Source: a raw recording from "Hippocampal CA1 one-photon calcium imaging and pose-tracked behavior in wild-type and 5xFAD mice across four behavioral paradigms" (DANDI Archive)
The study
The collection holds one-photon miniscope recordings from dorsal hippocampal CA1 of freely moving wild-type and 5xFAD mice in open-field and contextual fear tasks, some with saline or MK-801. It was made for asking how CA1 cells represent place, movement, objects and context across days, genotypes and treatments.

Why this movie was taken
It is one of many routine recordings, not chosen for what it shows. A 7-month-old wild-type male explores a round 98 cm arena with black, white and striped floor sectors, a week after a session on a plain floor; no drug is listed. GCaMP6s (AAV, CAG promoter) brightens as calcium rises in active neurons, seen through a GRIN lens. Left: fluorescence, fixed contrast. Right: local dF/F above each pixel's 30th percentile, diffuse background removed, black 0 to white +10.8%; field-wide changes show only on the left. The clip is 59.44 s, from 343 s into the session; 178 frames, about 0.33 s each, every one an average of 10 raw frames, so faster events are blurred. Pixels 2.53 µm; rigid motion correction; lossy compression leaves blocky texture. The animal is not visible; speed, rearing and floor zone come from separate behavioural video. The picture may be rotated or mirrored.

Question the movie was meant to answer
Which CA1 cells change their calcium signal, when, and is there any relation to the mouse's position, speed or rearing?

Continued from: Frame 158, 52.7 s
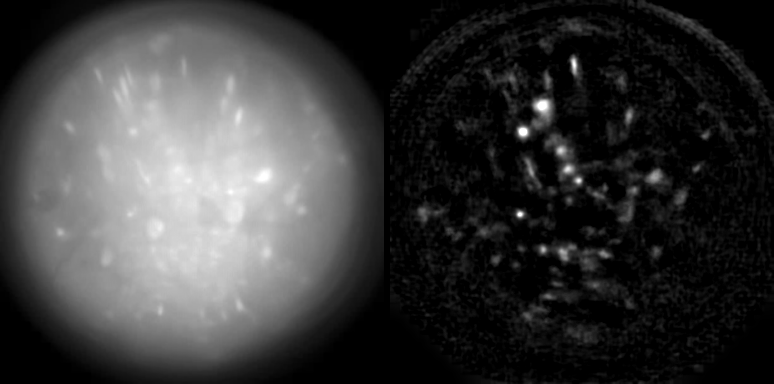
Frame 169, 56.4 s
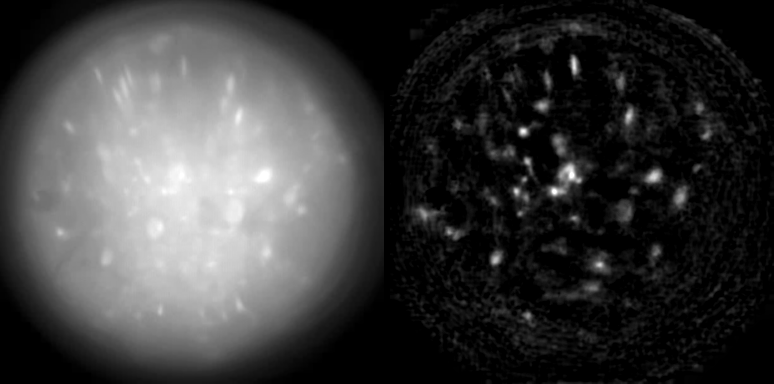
CA1 activity ebbs through staggered handovers, then a central group switches on abruptly. The uppermost of the two dominant neurons dims markedly by 54.4 s, while its neighbour fades more slowly and is still active at 56.4 s, so their firing is not locked together. Just below them, an elongated source strengthens from 53.4 to 54.4 s and then declines as a rounder spot appears at its lower end and peaks near 55.1 s. This ordered rise makes brain shift a weaker explanation for that streak than I suggested earlier; it is probably a neuron or process seen obliquely, with an active neighbour. Between the round bodies another neuron becomes moderately active by 55.7 s.

The chain of spots weakens until 55.7 s. By 56.4 s, an intense cluster lights at its lower end, conspicuous in raw fluorescence too, as separate cells toward the lower edge and across the field strengthen. Raw central haze also rises, suggesting shared excitatory drive with neuropil recruitment, although rim artefacts leave some focus change possible. The mouse had run at about 15 cm/s from 54 to 56 s, and no rearing is scored at the onset itself, so the group comes on during or just after a run.

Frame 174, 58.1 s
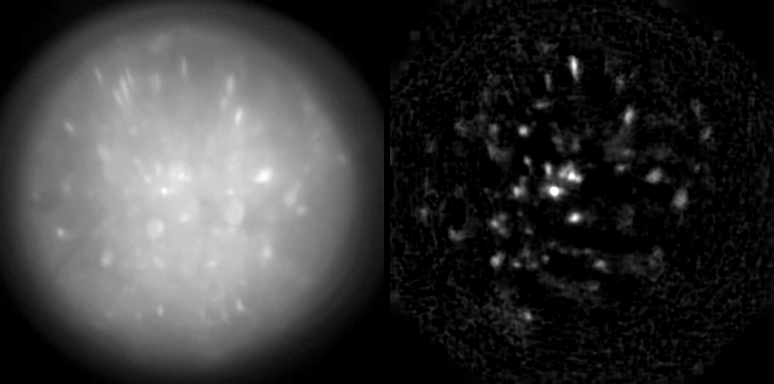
The central CA1 group separates into independently changing cells as the wider recruitment subsides. Its lower, compact neuron strengthens by 56.8 s and keeps brightening in raw fluorescence to 58.1 s, which indicates continued spiking after the shared onset. The upper part instead dims and breaks into smaller spots, while a neighbour beside it becomes distinct by 57.8 s, so this bright area contained several cells.

Between the round bodies, the neuron that was already moderately active steps up slightly at 56.8 s, holds, then sharpens at 58.1 s, probably from renewed firing. A small group near the smaller, brighter round body appears from 57.1 to 57.4 s, whereas neurons toward the lower edge and across the field fade, as expected if their firing slows and GCaMP6s releases calcium.

Raw central haze falls, mostly after 57.4 s, consistent with ebbing neuropil activity; this follows a short rearing (56.9 to 57.4 s) as mean speed drops to about 7 cm/s. The rim artefact also recedes, so focus change may contribute, but it poorly explains neighbours moving in opposite directions.

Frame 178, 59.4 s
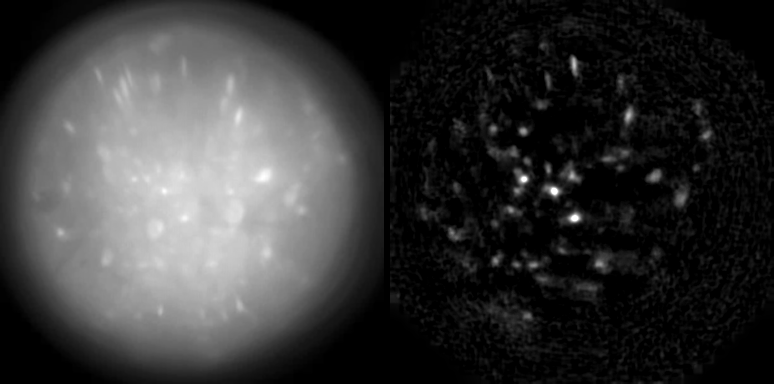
CA1 activity narrows to a few strongly active neurons while one recently active cell fires again. The neuron between the round bodies climbs further by 58.4 to 58.8 s and stays intense, supporting renewed firing. The compact central neuron also remains bright, narrowing only slightly by 59.4 s, so it probably kept spiking or is just starting to decay.

On the opposite side of that compact neuron, a cell faint at 58.1 to 58.4 s brightens by 58.8 s, is intense by 59.4 s and shows in raw fluorescence too, consistent with a fresh burst. It lies where the rounder spot below the elongated source peaked near 55 s, so it is probably the same neuron firing twice within about 4 s. Its dimmer neighbour weakens meanwhile. The upper central spots and the outermost member of the group near the smaller round body also fade, as GCaMP6s releases calcium. Raw haze does not rise, and the mouse is moving at about 5 cm/s by the wall without rearing, so this onset is local rather than field-wide.

Across the clip, staggered handovers alternate with joint recruitment. That fits changing place-cell ensembles, but a minute with few repeat visits ties no single cell to position, speed or rearing.

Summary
CA1 pyramidal cells combine CA3 and entorhinal input under local inhibition; spikes admit calcium, which GCaMP6s reports with a slow decay, here usually about 3 to 6 s. Activity was sparse and kept changing hands. One neuron at the rim of the larger round body led at 0.0 s, faded to a minimum near 12.8 s, brightened again from about 14 to 24 s alongside a close neighbour, and was faint after about 30 s. Other cells took over meanwhile, including a neuron beyond the smaller round body at 15.1 s. Cells switched on together at 13.1 to 13.4 s and, most widely, at 22.2 to 22.8 s; weaker joint rises came near 32, 38.6, 45 and 56 s, each giving way to staggered fading. Raw central haze, probably neuropil and out-of-focus cells with possible blood-volume or focus effects, tended to be higher when the mouse ran and often peaked around the start of rearing, most strongly at 28.9 s. A neuron beside the brighter round body surged at 47.7 s, and three compact neurons dominated at 59.4 s, one of them firing for the second time in about 4 s. Shared drive plus changing place-related input is a plausible explanation, not a demonstrated one.

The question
The movie with its behaviour record answers this partly. Which cells change, and when, is clear: different neurons lead at 0.0, 15.1, 22.8, 47.7 and 59.4 s. Onsets are known only to about 0.33 s, strong signals exceed the dF/F display ceiling so plateaus do not show sustained firing, and overlapping sources are not confirmed single cells.

Speed: field-wide raw fluorescence rises with speed over 2 s bins (r = 0.63, about 0.07 by circular shifting). Similar or stronger correlations appear in three of five other recordings (0.75 to 0.84), but not in this mouse's earlier session (0.09). Local dF/F shows no reliable relation to speed (r = -0.4, not significant), and the largest joint burst came at about 4 cm/s.

Rearing: field-wide fluorescence peaks within 0.7 s of rearing onset more than in any shifted alignment, both here and in this mouse's earlier session, more weakly in one other mouse and not in three others. Mean local dF/F is also raised around rearing here, but the number of new onsets is not. Brain movement during rearing could produce part of this.

Position: the joint rises near 32 and 38.6 s followed entry to a black and a striped sector by about 1 s, but recruitment is not enriched at zone crossings overall, and one pass per sector cannot establish place fields.

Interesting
1. Scattered cells switched on together, but only the events near 13 and 22 s clearly exceed shuffled timing; those near 32 and 38.6 s lie within chance, those near 45 and 56 s are borderline, and no rhythm is detectable. The 22 s burst occurred in slow movement without rearing and could be a population burst of the kind seen in pauses, or theta-linked synchrony, which other work finds in both locomotion and immobility during novel exploration [PMC12517686]. The field's rim also brightened then, so a small optical shift may add to it. Confidence in the joint onset is high, in its cause low. Test with full-rate demixed traces, frame-by-frame speed and local field potential.

2. Several sources on one side of the field are weak or absent in dF/F early and present later, and one gains raw contrast from about 34 to 43 units. Widely separated bright landmarks share a slow pattern, losing contrast until about 20 to 30 s and regaining it by 40 to 45 s, so slow focus drift is a strong candidate alongside a state change or sustained firing. Confidence is moderate. Compare longer traces with an activity-independent marker.

3. The two round bodies are about 45 to 50 µm across, roughly three times the 14 to 20 µm of the compact neurons, and change by only a few percent, although the larger one rises by 2 to 3% near 55 s. They are probably out-of-focus or merged structures, or cells with excess sensor or poor health; their size makes single in-focus pyramidal somata unlikely. Test with focal stacks and post-mortem staining.

